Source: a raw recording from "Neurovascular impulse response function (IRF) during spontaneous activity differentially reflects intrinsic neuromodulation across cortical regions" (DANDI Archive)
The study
The authors image the dorsal cortex of awake, head-fixed mice at rest to ask how population neuronal calcium, neuromodulator release and haemoglobin changes relate, while tracking pupil, whisking and body movement.

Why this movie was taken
One of many resting-state recordings, not chosen for its content; no stimulus. Female Thy1-jRGECO1a mouse with EEG electrodes and windows over both hemispheres, anterior up (picture may be rotated or mirrored). Left: neuronal calcium (jRGECO1a). Middle: norepinephrine (GRAB-NE). Right: total haemoglobin (blood volume). Same field in each; brighter is above that pixel's clip median, darker below. Black is outside exposed cortex. Single cells are not resolved. Excerpt of 54 s, 181 frames, 0.3 s apart; middle and right panels have every second frame interpolated. Ranges: calcium -7.6 to +11.1% dF/F, GRAB -3.9 to +3.1% dF/F, haemoglobin -2 to +2 uM. Fluorescence is corrected for haemoglobin absorption, but vessel artefacts can remain; motion and bleaching are uncorrected. No spatial scale. Recorded separately: pupil about 15% of eye diameter until 14 s, rising to 37-55% during 18-38 s, then falling to 27%; whisking and movement also increased from about 14 s.

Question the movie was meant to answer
How do calcium, norepinephrine and blood volume vary over the cortex and in time, and does their relation change with arousal?

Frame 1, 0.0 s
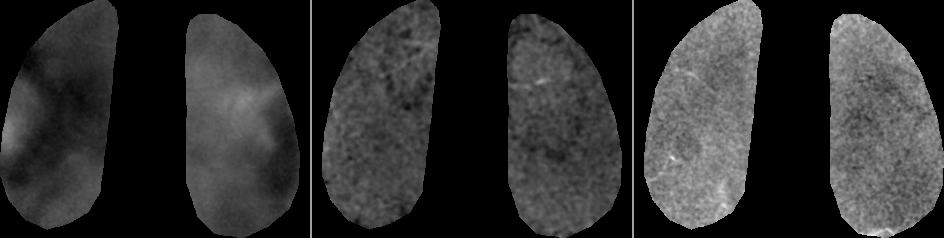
The dorsal cortex of an awake, resting mouse is at low arousal here, with the pupil only about 15% of eye diameter. Thy1-driven jRGECO1a reports calcium mainly in glutamatergic pyramidal neurons (PMC6181368), pooling their spiking and dendritic and axonal activity. GRAB-NE reports norepinephrine, known from other work to be released across cortex by widely branching locus coeruleus axons, whose shared activity rises with arousal (PMC10238096). Total haemoglobin tracks blood volume: local activity normally dilates arterioles within a second or two, whereas norepinephrine can constrict them, although reported effects on blood flow are mixed (PMC12516802), so the two influences may compete. The recording tests how these signals relate as arousal changes.

Neuronal activity is regional and asymmetric at this moment: one hemisphere has low calcium over much of its medial and central cortex beside an active lateral patch, while the other is more active centrally and quiet along its lateral edge. Norepinephrine is below its clip median almost everywhere, with little regional structure beyond fine mottling and vessel-like lines, fitting weak locus coeruleus output. Blood volume is near its median in the first hemisphere and slightly below it in the other, and does not copy the calcium map. That could reflect haemodynamic delay, but one frame cannot show it.

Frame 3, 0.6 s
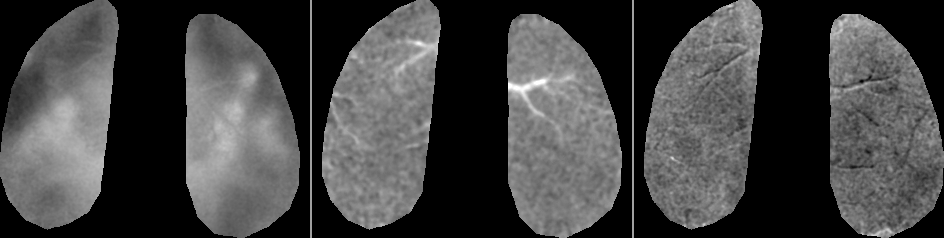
Pyramidal populations in different regions become active one after another within about half a second. In one hemisphere, the lateral calcium patch first strengthens and extends forward along the edge while medial cortex stays quiet. Central, medial and posterior cortex then become active as the anterolateral edge falls quiet. The other hemisphere's lateral edge, quiet at first, activates briefly while a central band persists. A wave travelling through intracortical and thalamocortical connections is one possibility, but three samples 0.3 s apart cannot follow propagation, and separate regional bursts would look the same.

GRAB-NE rises almost uniformly, by about 1.7%, to just below its median, as a burst from the widely branching locus coeruleus axons would predict. Blood volume falls slightly, but this is probably too soon to be norepinephrine-driven constriction. Bright GRAB branches coincide with dark haemoglobin lines, so they are likely vessel artefacts rather than perivascular release; shared haemodynamic or motion effects could also contribute to the diffuse GRAB rise.

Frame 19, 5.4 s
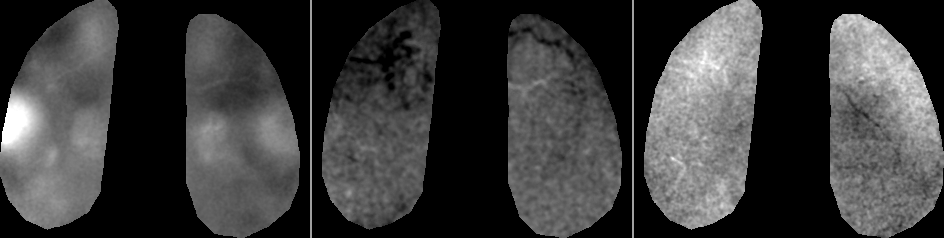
Lateral pyramidal populations alternate between synchronous bursts and silence, as in low-arousal slow oscillations described elsewhere. In one hemisphere, a lateral patch, possibly whisker somatosensory cortex, is active near 2.1, 3.9, 4.8 and 5.4 s, with calcium below median near 3.0 and 4.5 s. The opposite lateral patch joins at 3.9 and 4.8 s but only weakly at 5.4 s, so callosal or shared thalamic drive probably couples the sides loosely. The silences may be network down states, although summed calcium cannot show membrane potential.

From about 3.9 s, blood volume rises across anterior cortex of both hemispheres and broadly through the more active one, while posteromedial cortex of the other stays low. Beside the 3.9 s burst, the joining lateral cortex gains blood relative to the rest of the brain within about a second, so some local dilation follows a single burst. The wider spread suggests dilation pooled over several bursts or driven by shared vascular tone.

GRAB-NE falls by about 1% or more over the same seconds, most strongly anteriorly, where its dark branches overlie brightened vessels. Residual absorption probably deepens it there, but the fall also reaches posteromedial cortex whose blood volume stays below median, so norepinephrine itself probably declines and could permit dilation.

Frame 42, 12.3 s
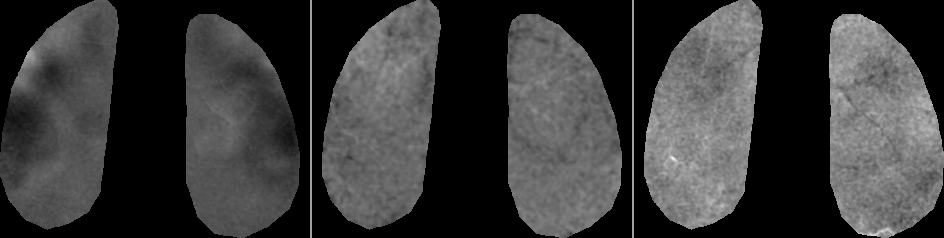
Pyramidal populations alternate between anterolateral and lateral cortex, and the two hemispheres now act more in step. Both lateral areas burst together at 5.7 s, the strongest paired burst so far, and again at 7.5 s. Paired anterolateral patches, possibly motor cortex, follow at 7.8 s. Much of the cortex falls silent around 8.4-9.0 s, one lateral area revives first at 10.8 s, and both fire at 11.1 s while anterolateral calcium falls deeply; by 12.3 s the lateral areas are silent. Shared thalamic or callosal drive probably pairs the sides, while local recovery or inhibition could produce the alternation.

GRAB-NE sinks to its lowest level near 7.2 s and stays low until 9.0 s, then recovers partway, from about 2% to 1% below its median, across both hemispheres by 9.6 s. Because the pupil is still small, this may be a minor locus coeruleus fluctuation, not full arousal. Anterior blood volume declines over the same period, compatible with constriction or fading dilation, while the initially low posteromedial cortex refills by 12.3 s. GRAB-NE was low there despite low blood volume, so residual absorption alone cannot explain it. One vessel branch is bright in both signals at 7.8 s, suggesting that motion also contributes to vessel artefacts.

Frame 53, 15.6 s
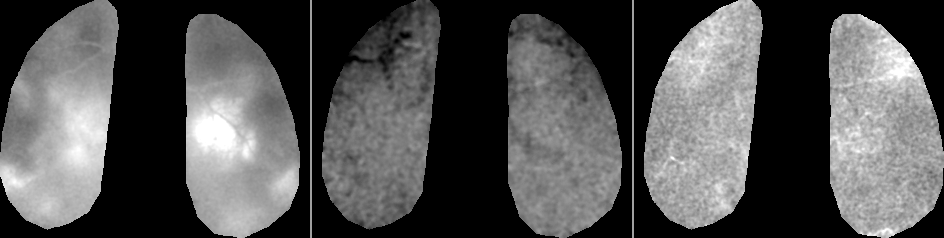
Pyramidal activity moves from anterolateral into medial cortex as the mouse begins to whisk and move. Paired anterolateral populations activate at 12.9 s and narrow to foci by 13.8 s. Calcium then spreads centrally at 14.4 s, dips at 15.0 s and surges to about 10% in central-medial cortex of both hemispheres at 15.6 s, at similar strength, with posterolateral patches. Given the movement, this probably includes limb or trunk sensorimotor areas, driven by motor commands and sensory feedback, although position alone cannot identify them.

Anterior blood volume climbs on both sides from about 13.2 s and levels off at 14.4-15.6 s, roughly a second after the anterolateral foci. This fits neurovascular dilation. Central-medial blood volume also starts to rise by 15.6 s.

GRAB-NE falls anteriorly to about 3% below its median in one hemisphere, along branching vessels where blood volume rises, but elsewhere stays at its low-arousal level, about 1% below. Residual absorption therefore probably explains much of the anterior fall; no cortex-wide norepinephrine surge is visible yet. Vessel lines dark in both signals at 15.0 s suggest movement artefact.

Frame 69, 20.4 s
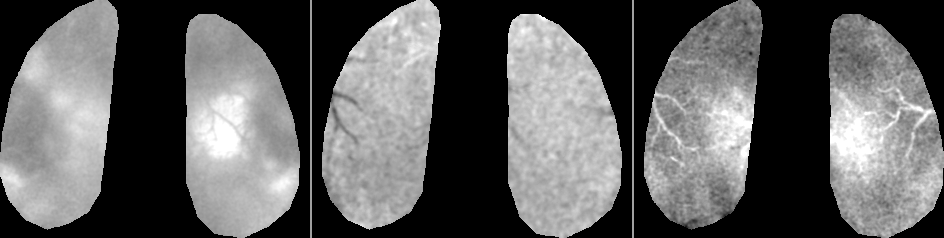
The mouse now enters the aroused state, and pyramidal activity changes mode. From 15.6 s calcium stays above its median in every region for about five seconds, highest centrally, medially and posterolaterally, with renewed central-medial peaks on both sides at 19.2-20.1 s. Lateral populations stop alternating between bursts and silence; their fluctuations shrink about threefold. Movement-related drive probably sustains the activity, while norepinephrine is known to suppress slow cortical oscillations (PMC10238096).

GRAB-NE rises about 2% across both hemispheres between 16.2 and 17.4 s as the pupil begins to widen, then climbs further by 20.4 s. In central-medial cortex it is already rising at 16.8 s while blood volume is still at its peak, so falling absorption cannot explain the start. A locus coeruleus burst is the likely cause, more convincingly than at 0.6 s.

Blood volume peaks at 16.2-16.8 s, within about a second of the calcium surge, fitting neurovascular dilation. It then falls by 18.0 s although calcium stays high, dropping below median anteriorly while a medial pool remains and refills by 20.4 s. Norepinephrine probably constricts vessels broadly while activity holds them open medially, although an initial dilation overshoot could also subside. Lateral surface vessels fill too; their dark GRAB-NE branches are absorption artefacts.

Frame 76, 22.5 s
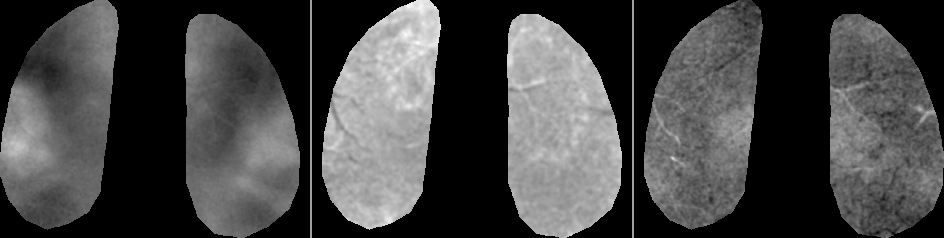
The sustained pyramidal activity ends, and blood then drains from almost the whole dorsal cortex while norepinephrine stays high. Central-medial calcium collapses within about 0.6 s after 20.4 s, and calcium falls from about 5% to near its median in every region by 21.9 s. Blood volume holds until about 21.6 s and then drops everywhere, leaving only a weak medial remnant by 22.5 s. Because activity was lost across the whole cortex about a second earlier, fading dilation can explain much of the fall. High norepinephrine could add constriction, but this sequence does not separate the two.

GRAB-NE dips at 21.6 s although blood volume is hardly changing, so absorption does not simply set it. Its rise by 22.5 s could include reduced absorption. A medial vessel flips from dark to bright in GRAB-NE there while staying bright in haemoglobin, so motion probably contributes near vessels.

As the steady activity ends, lateral populations, possibly whisker somatosensory, resume bursting: both hemispheres fire together at 22.2 s. By 22.5 s activity has shifted posteriorly and anterolateral calcium is low. Whisker feedback may drive this, but paired bursts also occurred before arousal.

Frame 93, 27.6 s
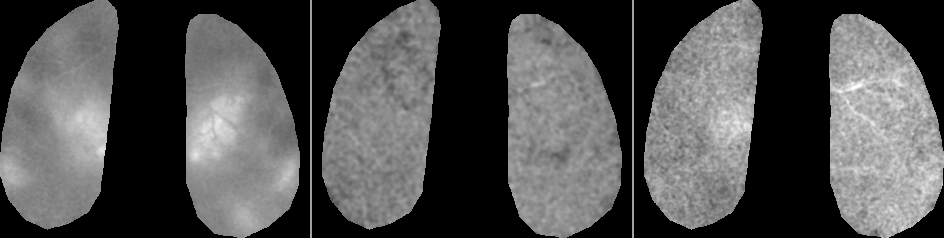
Pyramidal populations keep their paired alternation while the mouse remains aroused. Lateral and anterolateral cortex fall silent on both sides by 23.4 s, burst in both hemispheres at 25.2-25.5 s and weaken by 25.8 s. By 27.6 s central-medial cortex surges on both sides with posterolateral patches, a briefer and weaker version of the pattern at 19.5 s. These may be limb or trunk sensorimotor areas. Blood volume is focally higher beside the midline in one hemisphere, a hint of local dilation, though calcium there was low only 0.9 s earlier.

Elsewhere, GRAB-NE and blood volume swing oppositely across the whole cortex: blood volume bottoms at 22.8 and 25.8 s, with GRAB-NE peaking at 23.4 and 25.8 s, and both reverse within about a second. Blood volume leads or coincides, so norepinephrine released at these peaks did not cause those falls. Ring outlines that were dark at 16.2 s, when GRAB-NE was low, are bright at both peaks. They swing more than their surroundings while blood volume there does not, so they probably mark tissue with more sensor or less background, which absorption or movement would not explain well. Residual absorption may still add to the swings. GRAB-NE is near its median by 27.6 s despite the wide pupil, so norepinephrine may be falling, but high blood volume could also dim the signal.

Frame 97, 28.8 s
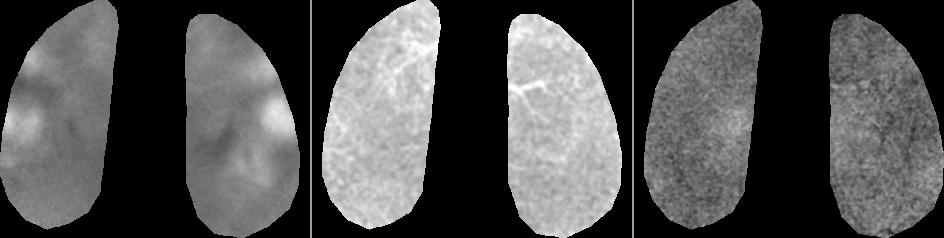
Pyramidal activity leaves central-medial cortex and returns to the lateral areas, repeating the arousal-time alternation. The medial surge collapses by 27.9 s, leaving a weaker anterolateral-to-central band. Lateral cortex then activates briefly in one hemisphere at 28.2 s. By 28.8 s, lateral populations burst on both sides, more strongly in the other hemisphere, with weaker posterior recruitment there. Whisker or movement feedback could drive this, relayed through thalamus and callosum.

GRAB-NE rises across both hemispheres, so my suggestion that norepinephrine was falling at 27.6 s now looks weak. Most of the blood-volume fall comes by 28.2 s, before the steepest GRAB-NE rise, so that rise cannot have caused it by constriction; earlier release still could. Simple absorption leakage should track blood volume without lag, so genuine release or movement may add to the rise. Bright vessel branches argue for some artefact. A blood pool beside one midline outlasts its calcium surge, fitting delayed local dilation, although it was already present at 27.6 s.

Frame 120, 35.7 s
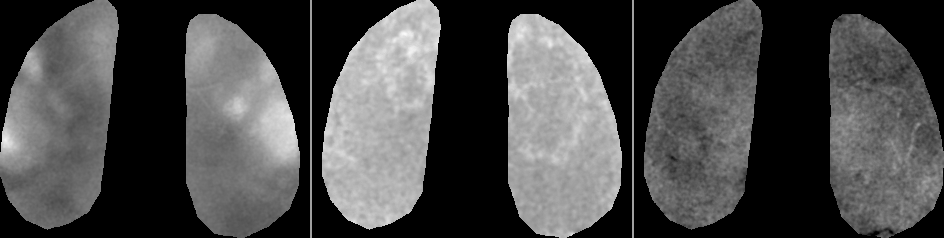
Pyramidal activity again settles into a sustained, cortex-wide rise and then returns to lateral bursts. By 30.0 s, lateral cortex falls silent as posterior populations, possibly visual, fire in both hemispheres, more strongly in one. Central foci emerge by 32.4 s. From 33.0 to 34.8 s calcium stays above its median in every region, with the strongest central-medial surge in one hemisphere and a weaker one opposite, a shorter version of the state at 15.6-20.7 s. By 35.4-35.7 s it has ended and lateral cortex bursts on both sides, probably following movement or whisker feedback.

Blood volume jumps broadly by 31.2 s, then persists posteriorly where calcium rose earlier. It pools around the central-medial surge and is highest there at 34.8 s, fitting local dilation. By 35.7 s it falls everywhere, as calcium does.

GRAB-NE is high at 30.0 s and low at 31.2 s, opposite to blood volume, but then climbs steadily through 34.2 s while blood volume is above its median in most regions. The medial pool leaves no matching GRAB-NE hole, so absorption leakage cannot dominate here, and norepinephrine probably rises with the widening pupil. Vessels dark in both signals at 30.0 s still implicate movement near vessels, and norepinephrine-driven constriction remains plausible but unproven.

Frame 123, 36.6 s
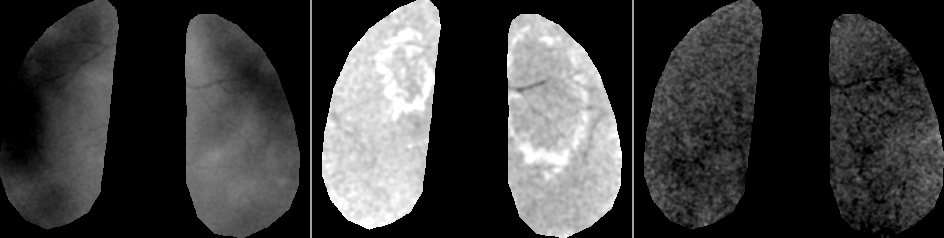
Lateral pyramidal populations fall silent after their paired burst, and the silence deepens most in one hemisphere. The bursts have collapsed by 36.0 s, leaving a faint central band on one side. That side's lateral cortex then drops far below median by 36.6 s, while a modest lateral patch reappears in the opposite hemisphere at 36.3 s before quieting anterolaterally. Medial and posterior activity is better preserved, so this is regional suppression, perhaps from recruited inhibition or lost thalamic and movement feedback.

GRAB-NE climbs across both hemispheres as blood volume falls almost everywhere, reaching about 1.2 uM below its median, while the pupil is still wide. A locus coeruleus burst could explain the diffuse rise, but it is too simultaneous with the blood-volume fall to have caused it. Earlier release could still be constricting arterioles, and dilation from the cortex-wide activity that ended about a second before is probably fading. The ring outlines brighten again without blood-volume counterparts, as expected if they amplify the same sensor signal, so part of the rise is probably real. A transverse vessel darkens in all three signals, pointing to movement or imperfect correction along vessels.

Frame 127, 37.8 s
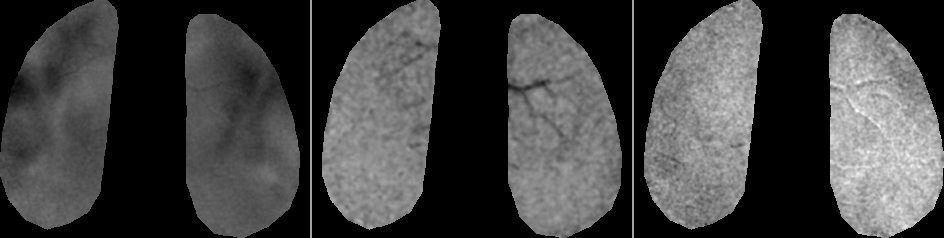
Blood refills both hemispheres within about 1.2 s, from well below to above median, more strongly in the hemisphere with the better preserved calcium. The filling is already well under way by 37.2 s, with that hemisphere's lateral cortex ahead. Calcium is below its median almost everywhere throughout, so a new neuronal dilation is an unlikely cause; the weak lateral patch at 36.3 s could account for only a local part. Recovery of shared vascular tone or movement fits the spread better.

Lateral pyramidal populations in the other hemisphere partly recover at 37.2 s, fall silent at 37.5 s and recover again by 37.8 s. Activity otherwise stays low, without a new paired burst.

GRAB-NE remains high at 37.2 s, when blood volume has already climbed to near its median, then falls by about 2% across both hemispheres by 37.8 s. A fall in norepinephrine therefore probably did not start the refilling. Locus coeruleus output may be declining as the wide-pupil period ends, but absorption could deepen the drop. The ring outlines fade together with the diffuse signal. Surface vessels stay dark in GRAB-NE while switching from dark to bright in haemoglobin, so movement or imperfect correction remains likely along vessels.

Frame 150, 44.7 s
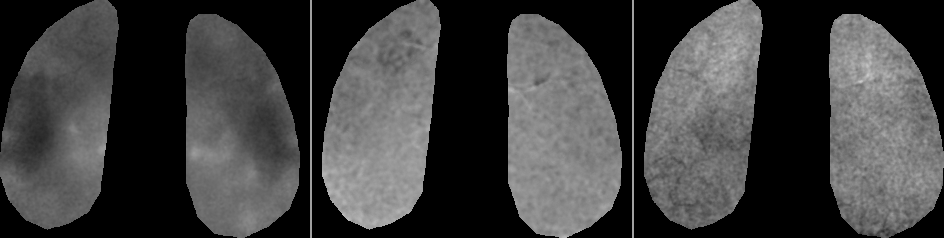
Lateral pyramidal populations keep bursting as the pupil narrows, but pairing loosens. One lateral area fires strongly at 39.0 s with only weaker activity opposite; by 39.6 s the opposite lateral edge has taken over, and at 40.8 s that side gives its largest burst of the interval with a weaker partner. The sides therefore still respond to each other or to a common input, but often out of step, which uneven callosal or thalamic drive could explain. Anterolateral patches remain paired at 44.1 s, and by 44.7 s lateral cortex is quiet on both sides with weak central-medial activity.

Blood volume rises at 40.2 s in an oblique band that only partly overlaps the earlier burst, and in the opposite hemisphere too, so local dilation explains only some of it. Blood volume then dips at 41.4 s, with GRAB-NE only near its median, and at 43.2 s before GRAB-NE peaks at 43.8 s, so the dips do not depend on a preceding norepinephrine peak.

GRAB-NE fluctuates around its median, lower on average than while the pupil was wide but still clearly above its level before arousal. Locus coeruleus output is probably declining without returning to the low-arousal state. By 44.7 s, one hemisphere has high GRAB-NE and low blood volume posteriorly, and the reverse anteriorly. Regional norepinephrine-driven constriction could produce this, but so could residual absorption.

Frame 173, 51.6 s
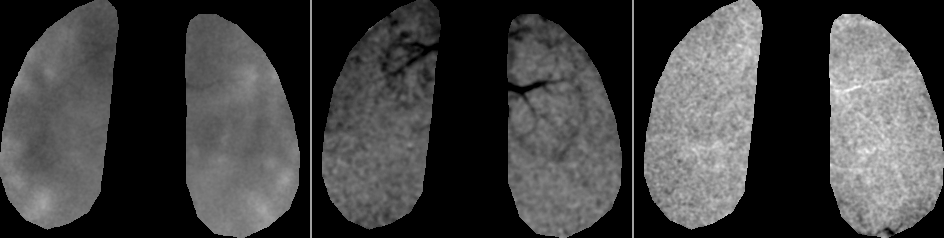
Norepinephrine and blood volume keep fluctuating, then reverse abruptly. GRAB-NE rises to about 1% above its median at 46.8 s while blood volume is steady, so reduced absorption cannot explain that rise. It is brief: by 47.4 s GRAB-NE is back near its median and blood volume rises rather than falls, contrary to delayed constriction. Blood volume then drops by 48.6 s, before GRAB-NE peaks again at 49.2 s, and remains low to 51.0 s while GRAB-NE moves between its median and about 1%. Vascular tone is therefore not following the fluctuations one for one, although slower constriction could still contribute.

By 51.6 s blood refills both hemispheres and GRAB-NE plunges, mostly anteriorly, along dark vessel branches. Norepinephrine may be falling, but absorption and movement probably exaggerate the drop.

Pyramidal populations keep shifting regionally: one hemisphere fires laterally at 45.6 s while the other's lateral cortex is silent, both lateral areas are active at 46.2 s, and anterolateral edges pair at 47.7 s. Paired anterolateral foci recur at 49.2 s. By 50.4 s, active edges flank mirrored silent bands, probably reflecting local inhibition under shared drive. Only modest foci remain at 51.6 s, so local activity alone probably does not explain the global refilling.

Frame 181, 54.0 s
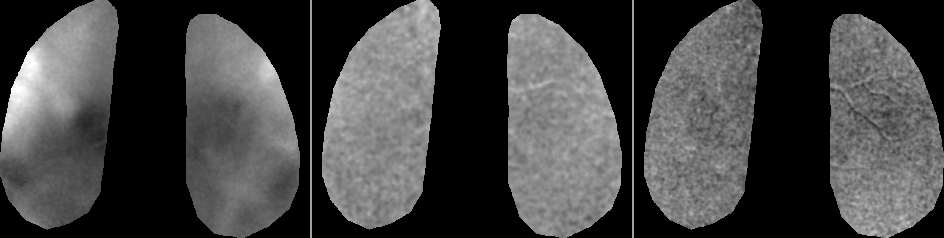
Pyramidal activity builds from scattered foci into a sudden, unequal burst on the two sides. One lateral area flickers briefly at 52.2 s, with posterior activity opposite, and subsides. Small patches form in the same hemisphere at 53.1 s. By 53.4 s they have merged into an elongated lateral patch while foci appear on the other side, and by 53.7 s a lateral patch is active there too. By 54.0 s, the first hemisphere's anterolateral and lateral populations fire strongly, with weaker edge activity opposite, while central-medial cortex is quiet on both sides. Local recurrent excitation may recruit neighbouring populations, with thalamic or callosal drive coupling the sides and inhibition quieting medial cortex.

GRAB-NE recovers across both hemispheres by about 52.2 s, so the 51.6 s plunge was brief and probably not a sustained norepinephrine decline. Blood volume falls alongside this recovery, leaving absorption a likely contributor. It then drifts slightly further down, mainly anteriorly and centrally, while GRAB-NE barely changes. Fading dilation or slow constriction could explain that, but the final burst came too late to have caused it. Paired bright and dark vessel edges still suggest movement.

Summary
Excitatory cortical neurons fire in regional, often bilaterally paired patterns. Local activity dilates arterioles, while norepinephrine from locus coeruleus axons is known from other work to spread broadly and can constrict them. At low arousal (0-14 s), norepinephrine was mostly low. Lateral populations burst and fell silent, sometimes on one side, then alternated with anterolateral cortex. As whisking and movement began, cortical activity changed mode: from 15.6 to 20.7 s calcium stayed high everywhere, most in central-medial cortex, and the lateral burst-silence alternation stopped. Blood volume peaked at 16.2-16.8 s. Norepinephrine rose about 2% across both hemispheres between 16.2 and 17.4 s, and blood volume then fell although calcium stayed high. Lateral bursting resumed at 22.2 s, interrupted by a brief central-medial surge at 27.6 s and a second cortex-wide episode at 33.0-34.8 s. After each cortex-wide episode ended, blood drained about a second later. As the pupil narrowed, GRAB-NE settled near its median, above its initial level, plunging briefly at 51.6 s, and the lateral areas paired less closely.

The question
The movie answers partly. Calcium varies regionally and within fractions of a second, GRAB-NE varies mostly globally, and blood volume combines both patterns. In 2 s averages GRAB-NE follows the pupil closely (r = 0.88), although a norepinephrine-insensitive sensor in another mouse also brightened by about 1.5% as its pupil widened, so not all of the rise need be norepinephrine. Local coupling, with a delay of up to about a second, is present in most regions, in some lateral bursts as well as in the medial pools at 16.2-16.8, 20.4 and 34.8 s.

GRAB-NE and blood volume oppose each other weakly before arousal (r = -0.25) and more strongly after it (-0.68, then -0.51), clearest near 23, 25.8, 36.6 and 51.6 s. Blood volume usually leads or coincides, so these fast swings are not norepinephrine constricting vessels after a delay. The insensitive sensor showed no matching fast opposition, and the GRAB ring outlines swing more than their surroundings without extra blood-volume change, so absorption alone explains them poorly. The best constriction-like sequence is 16.8-18.0 s, when blood volume falls after norepinephrine begins to rise and while calcium stays high. One arousal episode cannot establish constriction or a change in coupling.

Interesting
First, central-medial surges recur with posterolateral patches on both sides (15.6, 19.5, 27.6, 33.6 s), and a similar pattern appears in another recording of this mouse. They could be a movement-linked network joining limb or trunk areas with more posterior sensory cortex. I am fairly sure of the pattern but not of the areas. Atlas registration, limb tracking and surge-triggered averages would test it.

Second, arousal seems to switch cortex from lateral bursts and silences to steady activity: lateral fluctuations shrink about threefold at 15.6-20.7 s, then return at 22.2 s while the pupil is still wide. Movement-related drive may therefore matter as much as norepinephrine. I am fairly sure of the switch but not of its cause. Locus coeruleus silencing during movement would separate them.

Third, GRAB-NE ends above its initial level as the pupil narrows, averaging about 0.1% after 39 s against -1.3% before 16 s. Norepinephrine may outlast pupil dilation. Bleaching alone predicts the opposite drift, but the pupil also stays somewhat wider than at first, and my confidence is low. A ligand-insensitive sensor in the same state and locus coeruleus recordings over many episodes would test it.

